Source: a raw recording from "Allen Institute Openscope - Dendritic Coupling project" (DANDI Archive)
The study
Awake, head-fixed mice, free to run on a wheel, watch Gabor-patch sequences or natural movies whose learned patterns are sometimes violated. A dual-beam two-photon mesoscope images two depths of visual cortex at once, to test whether coupling between apical dendrites and cell bodies depends on how well visual input matches predictions.

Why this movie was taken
It is one of many recordings in that collection and was not chosen for its content, so it may be uneventful. Female mouse 641331 (Rbp4-Cre;Camk2a-tTA;Ai93, 182 days), primary visual cortex, GCaMP6f in layer 5 pyramidal neurons (brighter when calcium rises with activity). Left: nominal 20 µm, aimed at apical dendrites. Right: nominal 365 µm, aimed at cell bodies. A bright cell can ghost at the same spot in the other panel. Gabor sequences run throughout (four 0.3 s images, then 0.3 s blank, every 1.5 s); surprise sequences at 7.8-13.5 and 27.3-31.5 s. Mean running speed 0-2 cm/s. The clip is 0-39.56 s, 135 frames, about 0.3 s apart; two raw frames averaged, then a 3-frame running mean, so single images are blurred together. Spatially smoothed, more on the right; fixed contrast set separately per panel. Motion-corrected; no bleaching correction. Scale not recorded.

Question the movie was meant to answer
How does activity in the dendritic and somatic planes vary over time, and does it relate between planes or to regular versus surprise sequences?

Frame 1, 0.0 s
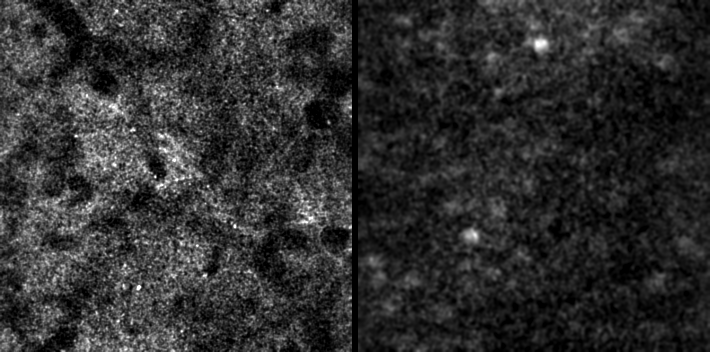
Layer 5 pyramidal neurons span most of the cortical depth: each soma sends an apical dendrite toward the pia, where its tuft branches in layer 1. Known work places feedback and other long-range input largely on that tuft, with much feedforward and local input landing nearer the soma; back-propagating spikes and dendritic calcium spikes link the two compartments. The experiment asks whether that link loosens or tightens when a learned Gabor sequence is violated. GCaMP6f reports the calcium entering with spikes or dendritic events, rising fast and decaying over several hundred milliseconds, so it follows bursts better than single spikes.

At this moment, during a regular sequence, the somatic plane looks sparsely active: two compact, soma-sized spots stand out while other putative somata are barely above background. One frame cannot tell whether those two cells are firing or simply carry high resting fluorescence. The superficial plane holds a diffuse mesh of fine labelled processes with scattered bright puncta, probably dendrites cut in cross-section. Long dark channels there are likely blood vessels, and the rounder voids vessels or unlabelled cell bodies. Neither bright soma has an obvious soma-sized counterpart above it, and shared position alone would not identify a cell's own tuft.

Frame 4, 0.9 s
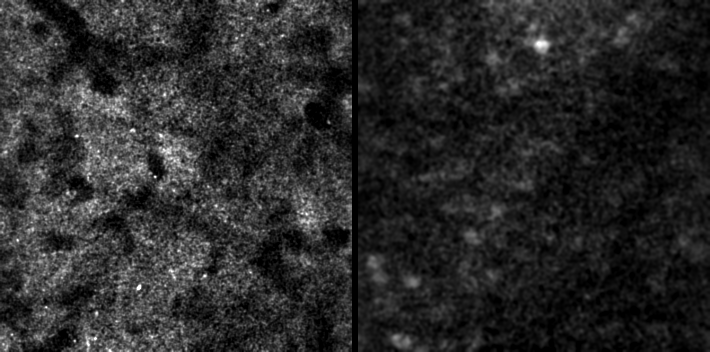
The lower of the two bright neurons is probably coming down from a burst fired before or around the start of the clip: its GCaMP6f signal fades steadily to near background by 0.9 s. That pace fits calcium being cleared and unbinding from the sensor, though the running mean stretches it. This partly settles the earlier question, because high resting fluorescence alone would not fade like this. The upper neuron stays bright, so it may be firing repeatedly or simply have a high baseline.

A small group of putative somata toward the lower left brightens gradually as that cell fades, most clearly the one nearest the lower edge. Different neurons thus seem to take turns within one regular sequence, but one pass cannot tie them to a particular Gabor.

In the superficial plane, a few thin processes below the central void and beside the right-hand void are lit at first and fade by about 0.9 s, while the mesh and bright puncta around them stay put. That fits dendritic calcium decaying after an event at or before the start of the clip, better than a change of depth. The fading soma could share that event, but nothing connects it to these branches. The first frame is also less averaged and noisier, so fine detail there deserves caution.

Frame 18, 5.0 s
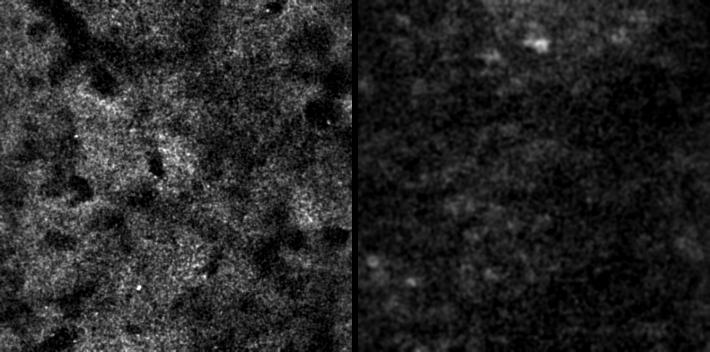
The layer 5 population stays sparse and grows slightly quieter across nearly three regular sequences, as the diffuse fluorescence of both planes sinks a little. The cell nearest the lower edge, which was brightening at 0.9 s, is close to background by 1.5 s, so it probably fired one brief burst. Its two neighbours stay faintly visible throughout, more like a resting signal than repeated bursts.

The persistent upper neuron dims to a low near 3.0-3.2 s, partly recovers by 3.8-4.1 s, dips again near 4.7 s and is recovering at 5.0 s, without ever vanishing. This suggests a raised baseline with slowly changing firing on top. The two lows are about 1.5 s apart, close to the sequence period, but two cycles are too few to show that the Gabors drive them. Its outline also broadens sideways, so a neighbouring cell or process could contribute.

The superficial plane shows no clear dendritic transient to match either soma. Its brightest puncta keep their position and strength, so the fainter ones that come and go are mostly noise in a sparse signal rather than a change of depth or coordinated tuft activity.

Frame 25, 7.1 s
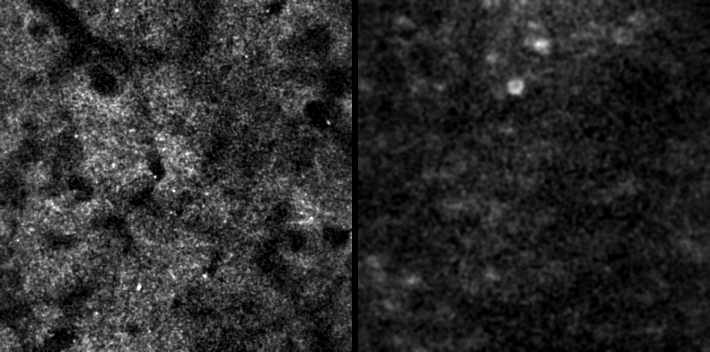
A previously silent layer 5 neuron switches on late in this interval, before any surprise sequence, so its response belongs to regular input or spontaneous activity. Its soma is indistinguishable from background through 5.9 s, appears by 6.5 s and keeps brightening to 7.1 s. The ring shape is what cytoplasmic GCaMP6f gives when it is excluded from the nucleus, marking this as a cell body cut near its middle. The climb lasts longer than a GCaMP6f rise to one brief burst, so firing probably continued, though the running mean stretches it.

The persistent upper neuron and its sideways extension are brighter near 5.3-5.9 s, then ease around 6.5 s. Neighbouring cells and the superficial mesh hold steady as the new soma emerges, so it is gaining calcium rather than coming into focus. The superficial plane shows no clear matching transient through 7.1 s, either because this moderate firing does not reach the tuft strongly or because the tuft lies elsewhere.

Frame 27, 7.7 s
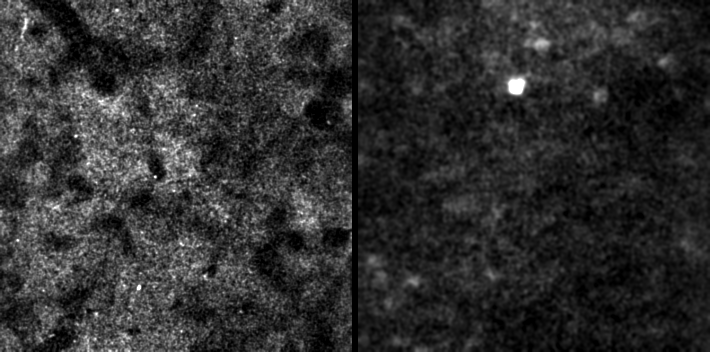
The newly active layer 5 neuron now fires hardest: its ring at 7.1 s becomes a uniformly bright soma by 7.7 s, and its steepest calcium rise falls within about 0.3 s of 7.7 s. The filled centre reflects display saturation, not calcium entering the nucleus, and hides any further rise. Two more putative somata emerge more weakly, one to its right and another nearer the right edge, while the persistent upper neuron dims. The main cell's rise began around 6.5-6.8 s, so the surprise block at 7.8 s cannot have started it, although averaging lets some early surprise-block activity into the last frame.

In the superficial plane, a thin process beside the upper-left vessel appears at 7.4 s and is bright by 7.7 s, its main rise falling in the same 0.3 s as the soma's. The surrounding mesh and puncta do not change and nothing darkens in exchange, so this is a local dendritic calcium transient rather than a depth shift. It lies well to the side of the bright soma, so it is not that cell's ghost from the other panel. In V1 layer 5 neurons, tuft signals that accompany somatic ones are thought to need high-frequency somatic firing or strong tuft input, while weaker somatic events fade before reaching the tuft (PMC6974354). The process staying dark during the soma's slower early climb fits that. With three somata rising together, however, one coincidence cannot say whose dendrite it is.

The diffuse glow also rises in both planes at once. Shared input could do this, but so could anything common to the two beams.

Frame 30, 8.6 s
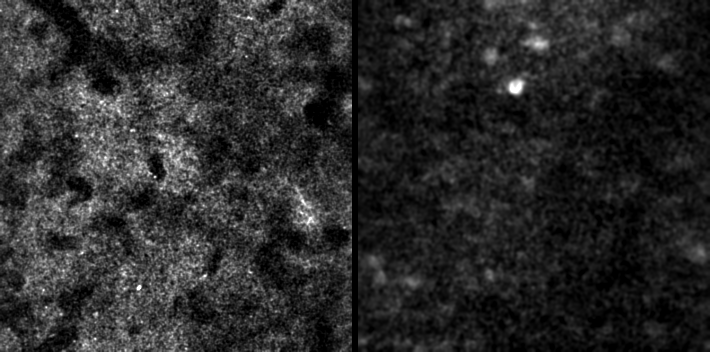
The main layer 5 neuron is leaving its burst as others become active. Its soma stays saturated through 8.3 s, then shrinks and regains a darker centre by 8.6 s, as expected if firing slowed and GCaMP6f released its calcium. The two weaker cells that joined it at 7.7 s peak by about 8.0 s and also fade, while a soma just above and to its left emerges, the persistent upper neuron brightens, and a spot near the lower right edge strengthens.

In the superficial plane, the upper-left process dims by 8.3 s and is nearly gone by 8.6 s, ahead of the still-bright soma, although clipping hides when the soma's own decline began. A thin, possibly branched process above the right-hand voids brightens through 8.6 s, and a short one appears near the top. Both stand out from an unchanged mesh, so local dendritic calcium is more likely than a shift of depth. The spot near the lower right edge rises in step with the branched process and is a possible partner, but they coincide only once.

The first surprise sequence has begun, but in a published version of this task only the fourth image is unexpected (PMC10860604). Here that would fall near 8.7 s, so the main cell's changes are not surprise responses, although frame averaging blurs that boundary for the latest risers.

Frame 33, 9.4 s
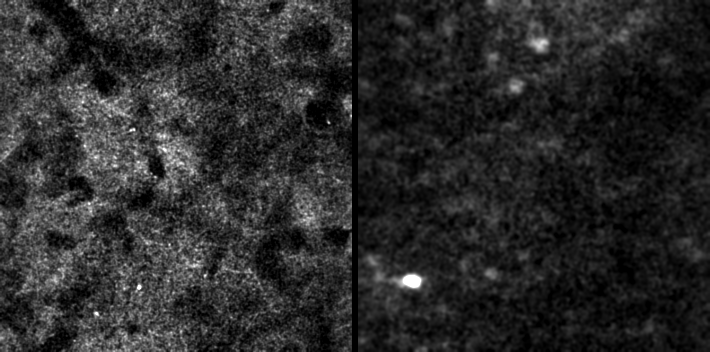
A layer 5 neuron in the lower-left group fires a strong burst as the main cell recovers. Its GCaMP6f signal climbs from faint at 8.6 s to saturated by 9.2 s and holds through 9.4 s, a steeper rise than the main cell's and far too local for a depth shift. A faint extension toward its neighbours may be a proximal dendrite or overlapping cells. The main cell has meanwhile faded to a dim soma, consistent with calcium clearance after firing slows.

Allowing for the running mean, which spreads a rise about 0.3 s earlier, the burst really starts at about 9.15-9.45 s. That is roughly half a second after the expected unexpected image appeared (8.7 s), in the blank or the start of the next sequence. This makes it the first candidate surprise response, but a late one, and one event cannot show a link. Slow running averaging 2 cm/s over 8-10 s is another possible influence.

Superficially, the branched process persists at 8.9 s, then fades into diffuse glow by 9.2 s, as a decaying dendritic transient would. It was bright before this soma fired and lies far from it laterally, so coupling between them is unsupported.

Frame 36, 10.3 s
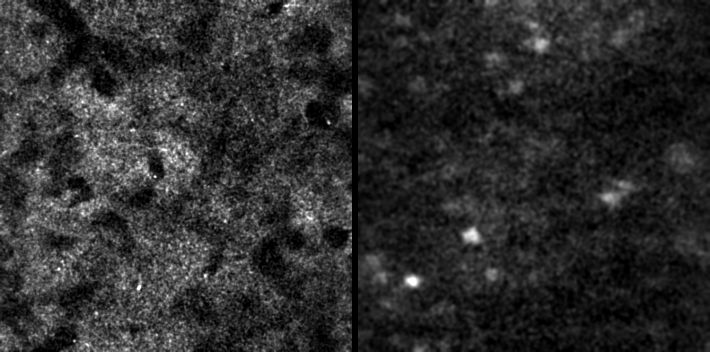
The layer 5 population passes activity from the bursting lower-left neuron to a new set of cells. That neuron stays saturated through 9.7 s, then its bright area shrinks by 10.0-10.3 s as firing probably slows and calcium is cleared. Meanwhile a soma just above and to its right, and a two-lobed source farther right, both appear faintly at 9.7 s and brighten together through 10.3 s. The soma is the cell that was fading from a burst at the start of the clip, so it is active during both regular and surprise sequences. The two lobes could be neighbouring somata or one soma with a proximal dendrite. A broad glow near the right edge also grows, probably from an out-of-focus cell.

Their near-synchronous rise suggests shared input. Because averaging smears it early, the main rise falls at about 10.0-10.6 s, around and just after the second expected unexpected image (10.2 s). A surprise response therefore remains possible, alongside ordinary Gabors, a delayed effect of the first surprise and spontaneous activity.

The superficial plane shows no clear matching transient. Some of its puncta fade, so a small focus change may contribute, but the steadier upper neuron argues against focus explaining everything.

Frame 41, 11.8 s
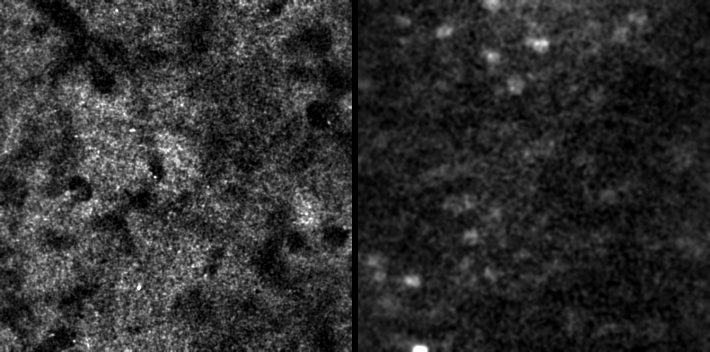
Layer 5 activity turns over again: the co-active cells recover while a neuron at the lower edge begins a strong burst. The paired source on the right is nearly at background by 11.2 s. The soma to its left stays bright through 10.6 s and fades more slowly, so it probably fired longer; the lower-left neuron also dims. The edge neuron emerges around 11.2 s and saturates by 11.5 s, far too steep and local for a focus change. Allowing for the averaging, its calcium really rises at about 11.5-12.1 s, around and just after the third expected unexpected image (11.7 s). It is a candidate surprise response, with ordinary Gabors, delayed effects or spontaneous firing as alternatives.

Several upper somata strengthen modestly from 11.2 s. One toward the upper left takes a clear step in the same 0.3 s as the edge neuron begins, so shared input is possible. A different cell has therefore led the response in each surprise sequence so far, which is hard to square with one fixed surprise-selective population.

Superficially, a thin oblique process below the upper-left vessel brightens faintly at 10.9-11.2 s and softens by 11.8 s; another appears near the left edge by 11.5 s. These could be weak local dendritic transients or processes entering focus. The first precedes the edge neuron's burst, and no continuity links them.

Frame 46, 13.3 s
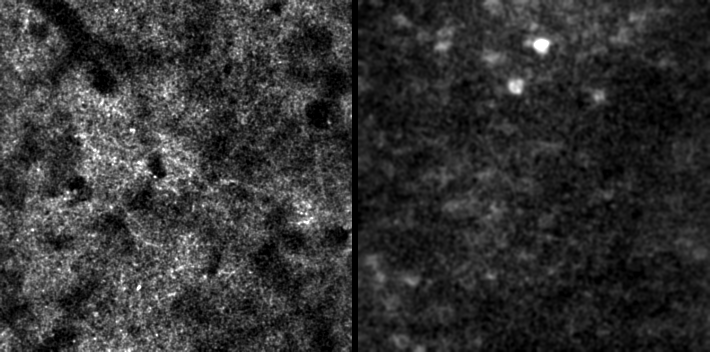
The persistent upper neuron now fires its strongest burst so far as the lower-edge cell recovers. Its GCaMP6f signal climbs from 12.4 s, saturates by about 12.7-13.0 s and holds through 13.3 s, while the edge cell falls most of the way to background by 13.0 s. The rise is concentrated in one lobe and the sideways extension brightens less, suggesting that the extension is a separate neighbour or process. It begins in the first half of the fourth surprise sequence, before its expected unexpected image (about 13.2 s), though a delayed response to the previous one remains possible.

The ring-shaped soma below it, the main cell of 7.7 s at the same spot, brightens sharply at 13.3 s. The soma to its right, which also joined it then, strengthens over 13.0-13.3 s. Both rise near the unexpected image, but averaging blurs their timing.

Superficially, many thin processes light up together at 13.0-13.3 s, around the central void, below it and beside the upper-left vessel, as the glow of both planes climbs. Almost everything that changes gets brighter, while the vessels, bright puncta and alignment stay as they were, so widespread dendritic calcium entry explains this better than a depth shift. Surprise, shared network input and arousal could all cause it; the mouse averaged 2 cm/s of running over 12-14 s.

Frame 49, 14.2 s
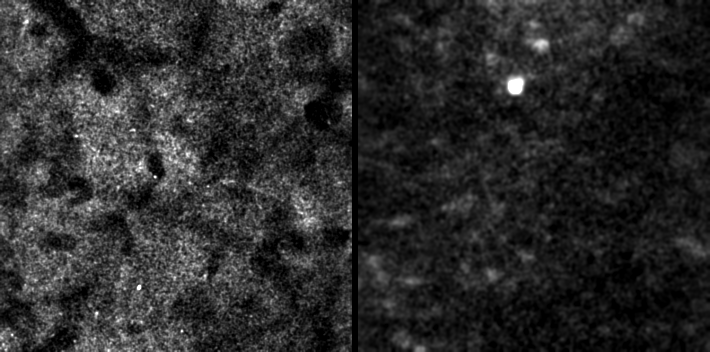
The main, ring-shaped layer 5 neuron takes over as the persistent upper neuron comes down from its burst. It saturates by 13.6 s and stays so through 14.2 s, while the upper neuron fades to a moderate glow, with its sideways extension still visible. These opposite changes in close neighbours show separate firing. Saturation hides whether the lower cell's calcium is still rising or already falling. The soma to the right fades to near background, probably after a brief burst, and a few weaker somata toward the upper left and lower edge flare with it.

The main cell's steep rise falls at about 13.3-13.9 s, during and just after the expected unexpected image (13.2 s). This makes it another candidate surprise response, although it burst once already without one. Its signal outlasts the surprise block into the next regular sequence, but slow calcium clearance could contribute.

The widespread superficial event peaks at about 13.6 s, when both planes are at their brightest so far, and most processes fade by 14.2 s as dendritic calcium is cleared. The process by the upper-left vessel is among them: it is the one that lit with this soma's burst at 7.7 s, and it again rises within the same 0.3 s. That is a second coincidence and supports, without proving, that it belongs to this cell's tuft. The soma to the right fired both times too, so it remains a rival owner.

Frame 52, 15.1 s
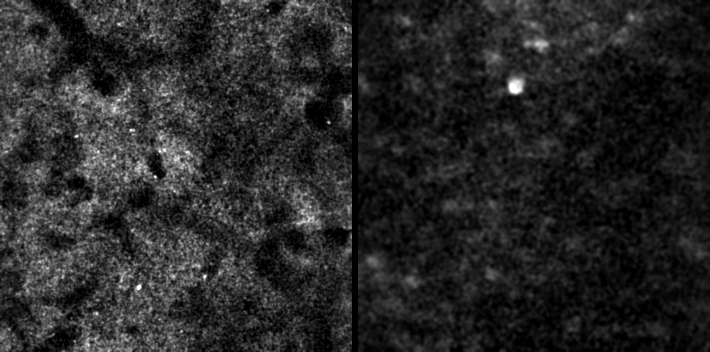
The main ring-shaped layer 5 neuron is now leaving its burst, and no other cell visibly takes over. Its soma stays saturated through 14.5 s, then the saturated area shrinks, and by 15.1 s it is uneven inside, as expected if firing slowed and calcium is being cleared. More than a second at saturation suggests repeated firing rather than one brief burst, although a very high peak hidden by the display limit could also take that long to decay. Its decline spans most of the first regular sequence after the surprise block.

The persistent upper neuron stays dim, leaving its sideways neighbour or process about equally bright. Two faint sources at the lower edge fade, and the lower-left group stays weak. The glow of both planes drops steeply with the end of the widespread event. This quieter population follows the return to regular input, but similar lulls occurred earlier, so one sequence cannot link them.

The upper-left process is back at its resting level by 14.5 s while the soma is still saturated, as it also dimmed first after 8.0 s. The dendrite may clear calcium faster or stop being invaded by spikes as firing slows; clipping of the soma exaggerates the difference. No other tuft transient is clear.

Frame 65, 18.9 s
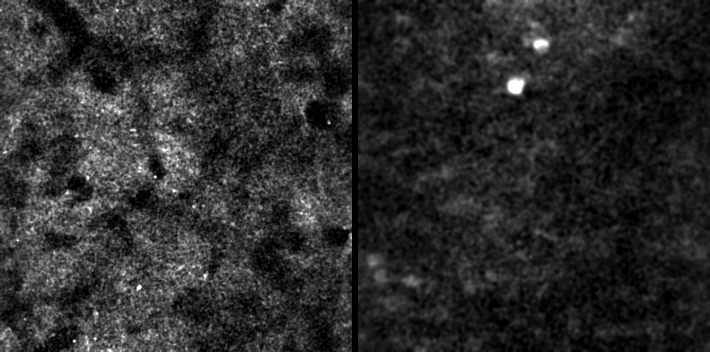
The main ring-shaped layer 5 neuron completes its recovery, then bursts a third time, during regular sequences, which weakens its earlier candidacy as a surprise response. Its soma fades to a dim ring by 16.2 s and is fainter at 17.1 s, then jumps to saturation between 17.7 and 18.3 s and holds through 18.9 s. With averaging allowed for, this burst begins at about 18.0-18.3 s, just after a fourth image, and the one near 13.3 s began in or just after that slot too. However, the cell did not respond at 16.2 s, and its saturation hid any response at 14.7 s, so any stimulus drive is unreliable.

The persistent upper neuron bursts first, climbing from about 16.2 s, saturating around 17.1-17.7 s, then easing as the lower cell fires. The same order occurred at 12.7-13.6 s, with a similar lag of under about a second. Two repeats could reflect chance or slowly varying shared input, and do not show that one cell drives the other.

Superficially, the process by the upper-left vessel lights for the third time, from 17.7 s to a peak at 18.3 s, fading by 18.9 s while the soma stays saturated. Its rise again falls in the same 0.3 s as the soma's, and this time it is almost alone in an unchanged mesh. The right-hand soma that shared the two earlier bursts stays quiet, which makes the ring-shaped neuron the better match. This is the best evidence so far for tuft-soma coupling: the process is probably part of this cell's tuft, or of a cell that fires with it, although it has not been traced. Calcium that reaches the tuft during strong somatic firing is usual in V1 layer 5 neurons (PMC6974354).

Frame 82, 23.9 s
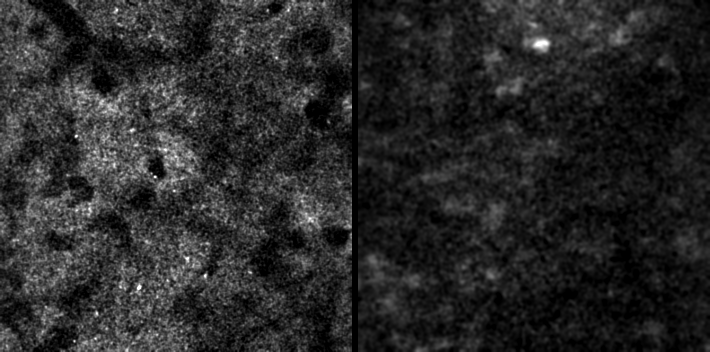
The layer 5 population settles into another lull as the ring-shaped neuron recovers during regular sequences. Its soma drops below saturation by 19.8 s, then fades more slowly to a faint trace by 23.9 s, consistent with calcium clearance after firing slows. A slight plateau around 21.0-21.3 s could reflect a few extra spikes. The cell passes three more fourth-image slots (about 20.7, 22.2 and 23.7 s) without another strong burst, further weakening any link to that image.

The persistent upper neuron stays bright through 20.7 s, dims through 22.1-23.0 s and recovers by 23.6-23.9 s, more slowly than the sequence repeats. Other cells fire briefly: the lower-edge source that was active near 0.9 s brightens again at 19.8-20.7 s, and a soma toward the upper left flares near 21.3 s. The soma to the lower right of the pair, which fired with the ring-shaped neuron near 8.0 and 13.3 s, now fires alone near 23.0 s. The upper-left process stays dark as it does so, which is further reason to assign that dendrite to the ring-shaped neuron.

Superficially, a thin process below the central void and others in the lower right brighten at about 20.4-20.7 s and are gone by 21.3 s, probably local dendritic transients. None traces to an active soma.

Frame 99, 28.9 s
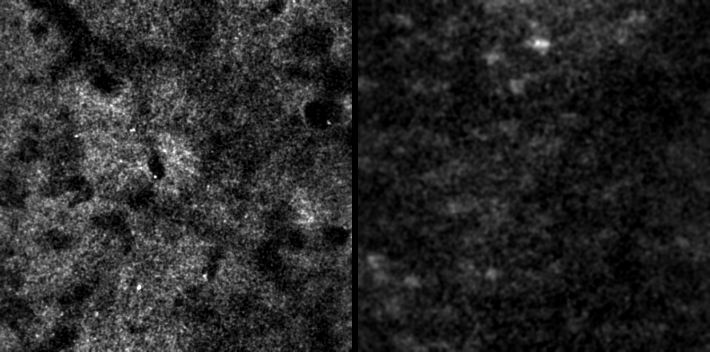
The layer 5 population stays in its lull as the second surprise block begins, with only brief or modest activity. One soma near the upper right flares by 24.8 s and is back near background by 25.7 s, probably a short burst during regular input. A cell to the left of the persistent upper neuron is brightest at 25.7 s, then eases gradually.

The persistent neuron dims from 24.8 s to a low near 26.6 s, then partly recovers by 28.9 s. Its recovery is already under way at 28.0 s, before the expected unexpected image near 28.2 s, so surprise cannot have started it. The ring-shaped neuron probably accounts for the faint spot below it, which becomes slightly more compact at 28.9 s without bursting. The first violation therefore brings no obvious population response by then, though a delayed one remains possible.

Superficially, short processes and puncta sharpen near the left and lower edges at 24.8 s, then disappear. They coincide with the upper-right burst but lie far from it laterally, and a depth shift could equally explain them, so coupling is unsupported.

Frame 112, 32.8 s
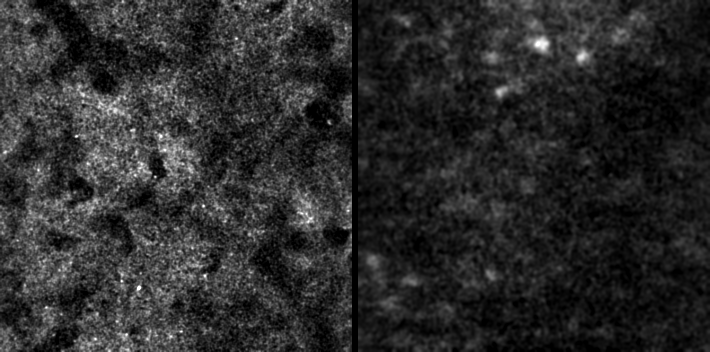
The persistent upper layer 5 neuron leads a modest revival of somatic activity in the second half of the surprise block. Its GCaMP6f signal strengthens by 30.1 s, is strongest and most compact at 30.7 s, then eases but stays bright. This rise follows the expected unexpected image near 29.7 s, but the cell's recovery had begun earlier and it burst repeatedly during regular input.

A soma to its right emerges between 30.7 and 31.6 s, around the third expected violation (31.2 s). It is a candidate surprise response, yet it brightens again by 32.8 s, after regular sequences resume, so the image alone is unlikely to explain its activity. A small soma beside the still-faint ring-shaped neuron appears only at 32.8 s, probably starting a separate burst. A broad glow near the right edge comes and goes over 31.6-32.8 s, probably an out-of-focus cell.

The superficial plane shows no sustained matching transient. A curved process near the lower voids at 30.7 s is gone by 31.6 s, and puncta sharpen by 32.8 s; local calcium or refocusing could explain either.

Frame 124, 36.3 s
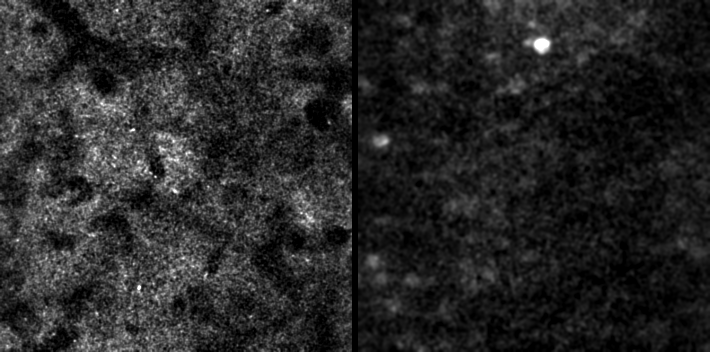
The persistent upper layer 5 neuron fires another strong burst during regular input, after its neighbours recover. It eases to a low near 34.8-35.1 s, then its GCaMP6f signal saturates by 35.7 s and holds through 36.3 s. The sideways extension stays dim, again suggesting a separate source. Averaging smears the rise early: a weak increase starts at about 35.4 s, and the steepest step falls at about 35.7-36.0 s, during the regular fourth image. That image, earlier ones or spontaneous firing could all be responsible, and nothing here requires surprise.

The soma to its right peaks near 33.4 s, regains a dark centre by 34.0 s and fades by 35.1 s, consistent with calcium clearance. The small soma beside the ring-shaped neuron fades by 34.0 s, so its activity was brief. The ring-shaped neuron stays weak, so this time it has not yet followed the upper cell's burst. A soma at the left edge, only faint near 34.5 s, brightens at 36.3 s.

The superficial mesh changes little during the upper burst. The process by the upper-left vessel stays dark, as expected if it belongs to the silent ring-shaped neuron rather than to this cell. Either the upper neuron's tuft lies outside the superficial view, or its firing does not reach the tuft strongly enough to show.

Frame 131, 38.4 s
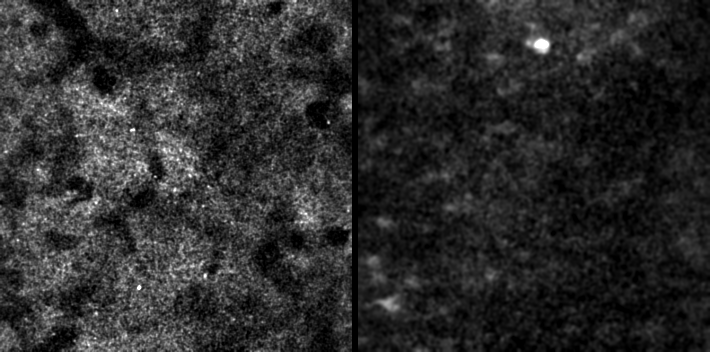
The persistent upper layer 5 neuron keeps firing, or holds very high calcium, through nearly two regular sequences. Its soma stays saturated from 35.7 to 38.4 s, too long for one brief burst unless clipping hides a very high peak. The ring-shaped neuron still has not followed, although it lagged the earlier bursts by about a second or less, which weakens the idea of a fixed firing order.

Other cells turn over around it. The left-edge soma fades after 36.6 s to a faint ring by 37.8 s, consistent with calcium clearance after a short burst. The soma to the upper neuron's right, last active near 33.4 s, brightens again at 36.9-37.5 s, so it fires repeatedly during regular input; it later looks drawn out obliquely, perhaps a process. Near the lower-left group, a new source emerges at 38.1 s and strengthens by 38.4 s; its tapered outline suggests a soma with proximal dendrites. Allowing for averaging, it begins at about 38.4 s, midway through a regular sequence, so surprise is not required.

Superficially, the mesh is steady and the process tied to the ring-shaped neuron stays dark. No tuft transient matches the sustained somatic signal, so either this cell's tuft is out of view or its firing produces little tuft calcium.

